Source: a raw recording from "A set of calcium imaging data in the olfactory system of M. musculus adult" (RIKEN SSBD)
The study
In vivo two-photon GCaMP imaging of the adult mouse olfactory system, from sensory neurons to mitral/tufted (M/T) cells, comparing activity during nasal airflow and during odors.

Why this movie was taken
It is one of a series of short scans of the dorsal olfactory bulb, apparently filed under a figure panel 2D; its exact role there is unknown. An anesthetized mouse expresses GCaMP3 (brighter when calcium rises), and M/T cell dendrites in glomeruli are imaged. No odor is listed; airflow condition and sniff times are unknown. Both panels show the same 509 x 56 µm strip, 0.66 µm per displayed pixel. Top: fluorescence in gray, fixed contrast, lightly smoothed. Bottom: dF/F against the whole-movie mean, 5 µm blur: black no change, red +12%, yellow +32%, white +60% or more, blue -10%, cyan -20%. 120 frames, 0.061 s apart, 0.0 to 7.3 s from recording start. There is no motion or bleaching correction, so tissue movement, focus shifts or bleaching can also change dF/F. Because the baseline is the movie's own mean, colors are relative to it, not to a resting state. The recording was not selected for its content and may be uneventful.

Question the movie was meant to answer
Without a listed odor, does M/T dendrite fluorescence change over these seconds, and if so where, when and with what timing?

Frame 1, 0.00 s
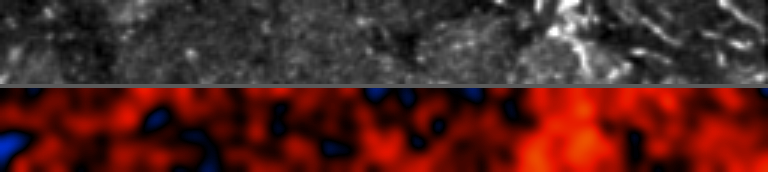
The strip crosses the glomerular layer of the dorsal olfactory bulb, where mitral and tufted (M/T) cells spread their apical dendritic tufts. Each glomerulus normally gathers axons from sensory neurons sharing one odorant receptor. Their glutamate excites the tufts, while periglomerular and short-axon cells shape that drive by inhibition. Calcium enters the dendrites through synaptic receptors and voltage-gated channels, so GCaMP3 reports local excitation and spiking, smoothed over hundreds of milliseconds. In other work, airflow alone can drive about half of glomeruli, with strengths that depend on the receptor, partly because sensory neurons respond to mechanical force [PMC13116878]. With no listed odor, the movie asks whether glomeruli change together or separately, and whether they follow a rhythm.

Fine-grained, rounded patches of neuropil are probably glomerular tufts, with darker gaps between them. One patch is crossed by a thick, brightly labelled branching process, probably a dendritic trunk, and thin dendrites run through the tissue beyond it. This trunk-bearing glomerulus stands highest, averaging about 15% above its movie mean, and the dendrites beyond it about half that, while most other neuropil is patchily and only slightly above its own. The dendrites there may have been caught during elevated calcium, but later bleaching or focal drift could make an opening frame look high, and one frame cannot separate these.

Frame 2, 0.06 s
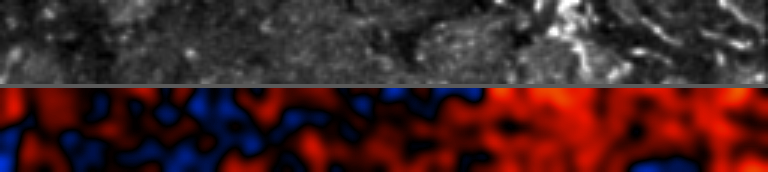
The trunk-bearing glomerulus already loses nearly half of its opening elevation over this single 61 ms step, from about 15% to about 8% above its movie mean, so its M/T tuft may be past the peak of a calcium rise that began before the recording. The trunk above it holds near 13% and the thin dendrites beyond near 7%. Because the elevation covers the same region in both frames, it is unlikely to be single-frame noise. Calcium left from an earlier burst would fade like this, but a small focus shift would also do it, so the cause remains open.

Elsewhere, the glomerular neuropil has slipped from slightly above its mean to a patchwork on either side of it. These patches rearrange within one frame and do not follow glomerular outlines, as a shared input to one tuft would probably make them do. They are therefore more likely photon noise or slight tissue movement than separate tufts switching on and off.

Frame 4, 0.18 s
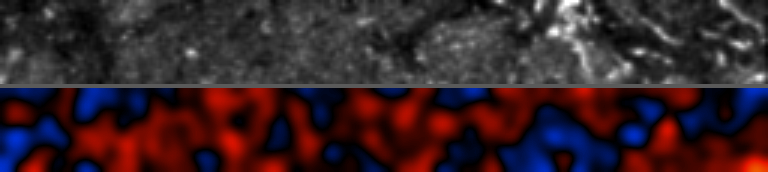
The trunk-bearing glomerulus and the thin dendrites beyond it lose their opening elevation. The glomerulus falls from about 8% above its movie mean to 3% and then to about 4% below, while the trunk and dendrites come down to near their mean. Slow bleaching or drift should not end so abruptly in one region, which weakens that earlier suggestion.

Calcium being pumped out of the tufts after a burst before the recording is one explanation. GCaMP3 fluorescence decays with constants of roughly 150–220 ms in other preparations [PMC4429559; PMC4630588], so the speed alone does not exclude it, although GCaMP3 odor responses in the bulb return more slowly. The darker gaps between dendrites fall too, so a brief focus shift from breathing or heartbeat also remains possible, even though the processes barely move sideways.

The neighbouring glomerulus does not follow in step. It rises slightly to about 6–7% at 0.12 s, filling much of its outline, while the trunk-bearing one is already falling, and fades by 0.18 s. That difference hints at separate timing in the two tufts. Other neuropil stays within its flicker.

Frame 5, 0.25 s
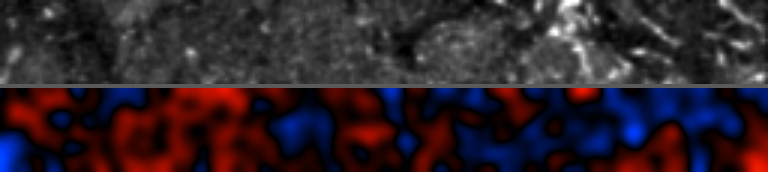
The M/T dendrites show no new calcium event in this step. The trunk-bearing glomerulus does not regain its opening elevation: its core moves from several percent below its movie mean to a patchwork just under or around it. Many of the thin dendrites beyond, and the darker tissue between them, now sit a few percent below theirs, although patches above the mean remain nearby. If the opening signal was calcium left from an earlier burst, no fresh excitation has renewed it. A focus shift that ended, or settled at a new depth, would look the same, and the shared change in dendrites and gaps still allows that.

On the far side of the strip, a broad stretch of neuropil stays slightly above its mean for a second frame, but its patches shift within it and a neighbouring area falls below. Without a rise that fills one glomerulus and then decays, this is probably still noise or tissue movement rather than sensory drive.

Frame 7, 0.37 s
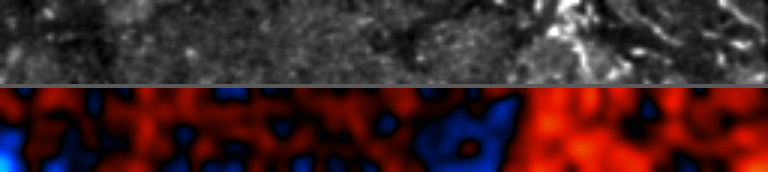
The trunk-bearing glomerulus brightens again, consistent with renewed calcium entry into its M/T tuft. It climbs from just below its movie mean to about 12% above within one frame and holds there at 0.37 s, by when the trunk above has caught up and most of the thin dendrites beyond are also raised, by about 5%. The trunk's one-frame lag may come only from the line-by-line scan. The neighbouring glomerulus stays about 3% below its mean, with a sharp border between them, and the rest of the neuropil barely changes. Input to one glomerulus and its surroundings would produce such a border, and a rise over 60–120 ms is plausible for GCaMP3.

This return to near the opening level rules out one-way bleaching as the cause of the dip. However, the darker gaps between dendrites brighten too, so a local focus shift, perhaps with breathing, could contribute. Anesthetized mice breathe about two to four times a second [PMC7378796], so breath-driven input and breath-driven movement could share this timing. Two elevations do not establish a rhythm.

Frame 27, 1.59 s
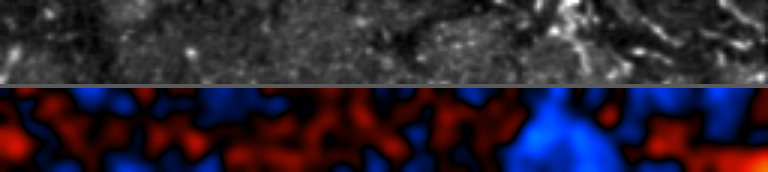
The trunk-bearing glomerulus has now gone through a run of rises and falls about 0.35 s apart, as repeated drive to its M/T tuft would produce. After 0.37 s it peaks at 0.67 s, about 15% above its movie mean and higher than before, then at 1.04 s, about 9%, and 1.41 s, about 7%. The dips between deepen to about 12–13% below, where this frame catches it. Both peaks and dips have slipped since the first second, which early bleaching, settling tissue or falling calcium could cause. Each rise takes two or three frames and each fall three or four, a pace that GCaMP3 can follow in part.

The neighbouring glomerulus is less regular. It stays mostly below its mean through the 0.67 s high, then jumps from about 8% below at 0.92 s to 10% above at 1.04 s. It rises again with its partner at 1.41 s but is still raised at 1.53 s, when the partner is about 9% below. Variable input to each tuft would explain this; uneven tissue movement could too.

A thin process at the opposite end of the strip, faint at 0.37 s, brightens gradually to be distinct by 1.59 s. This slow change, perhaps focal drift or its own calcium, does not follow the fast rhythm.

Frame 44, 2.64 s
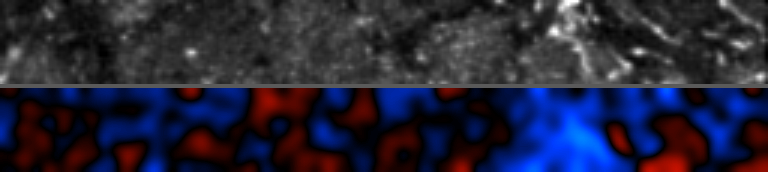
The trunk-bearing glomerulus continues its rhythm through three more cycles, and its M/T tuft again ends about 12% below its movie mean, as at 1.59 s. It peaks at about 5% above at 1.72 s, 11% at 2.09 s and 10% at 2.39 s, with dips of about 11–13% below between them. The later highs nearly match the one at 0.37 s, so there is no lasting calcium loss or build-up.

The spacing of about 0.35 s lies within the range of anesthetized breathing. Breath-driven input is a plausible source, because M/T cells lock to the sniff rhythm without odor in anesthetized mice [PMC7378796]. The gaps between dendrites brighten too, so breath-linked movement or out-of-focus fluorescence may add to it. Sideways movement stays well below a micrometre, but focus is not measured.

The neighbouring glomerulus barely responds at 1.72 s, then joins at 2.09 and 2.45 s more weakly, at about 4–6%. Its last high comes about a frame later and is still above its mean at 2.58 s, when its partner is already below. The other neuropil mostly flickers.

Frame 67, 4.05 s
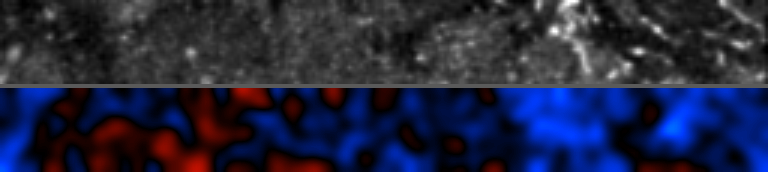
The trunk-bearing glomerulus completes four more cycles, with highs that shrink from about 12% above its movie mean at 2.76 s to 9% at 3.13 s and only 3–5% at 3.50 and 3.80 s. Its M/T tuft keeps falling to about 8–13% below between them, so it shows no lasting calcium build-up. Inhalations that differ in airflow could vary the drive in this way.

The neighbour follows a different course. It brightens with its partner at 2.76 s, stays near or below its mean at 3.13 and 3.50 s, and then responds more strongly than its partner. Both begin to rise at 3.74 s and peak at 3.80 s, the neighbour at about 7% and the trunk-bearing glomerulus at about 5%. The neighbour then nearly fills its outline at 3.86 s and is still raised at 3.93 s, when its partner is about 6% below. Both are below their means by 3.99 s.

Sensory input that differs between the two receptors' axons could reverse their relative strength from breath to breath, and the fit to one glomerulus favours some real activity. Uneven tissue movement remains possible. Other neuropil mostly flickers.

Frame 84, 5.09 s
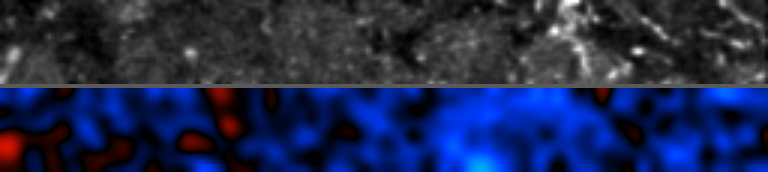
The trunk-bearing glomerulus still rises and falls once per cycle. Its highs recover to about 9% above the movie mean at 4.17 s and 10% at 4.54 s, then drop to about 4% at 4.85 s, with dips to about 9–13% below. The spacing stays near 0.35 s, so breathing remains the likeliest pacemaker, and the M/T tuft shows no lasting calcium build-up.

The neighbouring glomerulus nearly drops out of the rhythm. It reaches only about 3% above its mean at 4.17 s, sinks to about 9% below at 4.42 s, rises weakly just after the 4.54 s high, shows no comparable rise at 4.85 s and is about 10% below at 5.03–5.09 s. Its partner cycles on, so variable sensory drive or local inhibition could make one tuft skip breaths.

By the last frame much of the strip is slightly dimmed, while the process at the opposite end, which has brightened gradually since 4.05 s, and a small isolated process nearer the middle stand out. Such gradual, mixed changes suggest slow focal drift, or calcium in single processes, on top of the fast rhythm. They leave the neighbour's low partly ambiguous.

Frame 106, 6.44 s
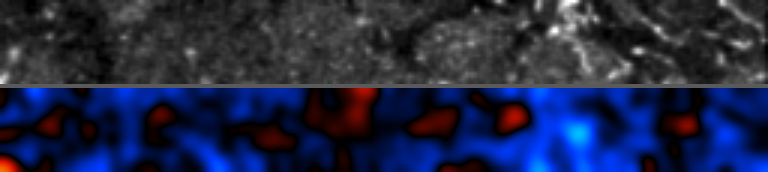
The two adjoining glomeruli still cycle around a steady level, with no sustained calcium rise in their M/T tufts. The trunk-bearing one peaks at 5.21, 5.52, 5.89 and 6.20 s, about 7–8% above its movie mean each time, and ends about 12% below. These highs are smaller than the one at 0.37 s, so mild bleaching, drift or weaker drive may have lowered them since the start.

The neighbour recovers from its 5.09 s low and gives one of its strongest rises, about 10% at 5.58 s, one frame after its partner's peak. It is still about 6% above its mean at 5.64 s, when the partner is about 7% below. It then stays near its mean during the 5.89 s high. At 6.20 s both stand about 7% above, the thin dendrites join by 6.26 s, and at 6.32 s the neighbour remains raised while its partner has dipped below. Both have lost the elevation by 6.38 s.

The neighbour has outlasted the trunk-bearing tuft repeatedly, as at 1.53 and 3.93 s, which suggests a later-falling breath-driven input or longer-lasting excitation in that glomerulus. Uneven movement could also delay it. Other neuropil mainly flickers.

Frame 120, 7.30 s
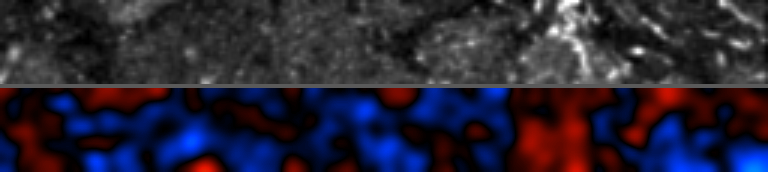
The trunk-bearing glomerulus completes two more cycles and begins another, without lasting calcium build-up in its M/T tuft. It reaches about 5% above its movie mean at 6.56 s and about 9% at 6.93 s, when most of the neighbour is also raised by about 6%. Both lose this by 6.99 s, and the trunk-bearing glomerulus is lowest at 7.12 s, about 13% below. It jumps back to about 8% above at 7.24 s and weakens slightly by 7.30 s. The last highs lie about 0.31 s apart, close to the suggested 0.35 s repeat given the frame spacing, and probably follow breathing.

The neighbour joins the 6.93 s high but stays mixed during the next, so the two tufts still do not cycle as a fixed pair. Breath-to-breath differences in airflow-driven input could cause this. The rhythmic change covers the whole trunk-bearing tuft and its trunk and stops at the glomerular edge, as shared excitation of one glomerulus would. Movement through focus can also change a bright trunk and its surroundings together, so it is not excluded. Distant neuropil mainly flickers. The movie shows rhythmic local fluorescence that fits breath-paced calcium but cannot prove it.

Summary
In each glomerulus, M/T dendritic tufts receive glutamate from sensory axons, shaped by local inhibition. GCaMP3 reports the resulting calcium with a lag, and its brightness here also depends on focus. The trunk-bearing glomerulus began about 15% above its movie mean, fell below it by 0.18 s and rose again by 0.31–0.37 s. It then cycled throughout: 22 highs, including the opening one, spaced 0.31–0.37 s apart, about 0.345 s on average (2.9 per second). This is within the anesthetized breathing range of 2–4 per second [PMC7378796]. Highs reached about 3–15% above the mean and dips usually about 8–13% below. Its trunk and the dendrites beyond followed the same rhythm, the dendrites less strongly.

The adjoining glomerulus followed more weakly and irregularly. It missed the 0.37 and 0.67 s highs, responded strongly at 1.04, 1.41, 3.80 and 5.58 s, and nearly dropped out from 4.4 to 5.1 s. On average it ran slightly later, by about 20 ms, and often outlasted its partner, as at 1.53, 3.93, 5.64 and 6.32 s. More distant neuropil mainly flickered, and no tuft built up lasting calcium.

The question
The movie answers this partly. Fluorescence does change without a listed odor, as a regular rhythm centred on one glomerulus, less consistently in its neighbour and the nearby dendrites.

The cause is not proven, but breath-paced calcium activity is the better-supported reading. The change covers the tuft and trunk evenly, drops sharply at the glomerular edge and differs in strength and timing between neighbours. No structure clearly dims while the tuft brightens, as some should if tissue moved through focus. In another recording of this series one glomerulus carries a similar rhythm while a bright neighbour barely does. In other work, M/T cells lock to sniffing without odor [PMC7378796], and GCaMP3 carries breathing-frequency power before odor [PMC4429559]. Its decay, roughly 150–220 ms in other preparations [PMC4429559; PMC4630588], permits falls over about 0.2 s. Against this, gaps between dendrites brighten by the same fraction as the dendrites, and a tiny sideways movement, on the order of 0.1 µm, shares the rhythm, so movement or out-of-focus light may contribute. Without a breathing record, sniff timing cannot be assigned.

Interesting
1. The neighbour skips cycles, changes strength and tends to fall later than its partner. Different mechanosensitive input or inhibition could make each glomerulus follow airflow differently. My confidence in the variation is high, in a neural cause moderate. Recording breathing, blocking nasal airflow while ventilation continues, and imaging a calcium-insensitive red label in the same dendrites would separate input from movement.

2. The strongest swings fill one glomerulus and its trunk. This glomerulus may be especially airflow-sensitive, since airflow drives only about half of glomeruli and to differing degrees [PMC13116878], or its bright processes may cross the focal plane more sharply. I favour the first, with moderate confidence. A depth stack would predict the brightness change per micrometre; blocking glutamate receptors should remove only the synaptically driven part.

3. The rhythm sits higher in the first second than later, in both its highs and its dips, and fluorescence then declines slightly in most regions. Early bleaching, settling tissue or fading calcium could cause this. Confidence in any one cause is low. Separately, a process at the far end brightens and dims slowly, off the fast rhythm. Repeated recordings after varied dark intervals and at different laser powers would test bleaching.

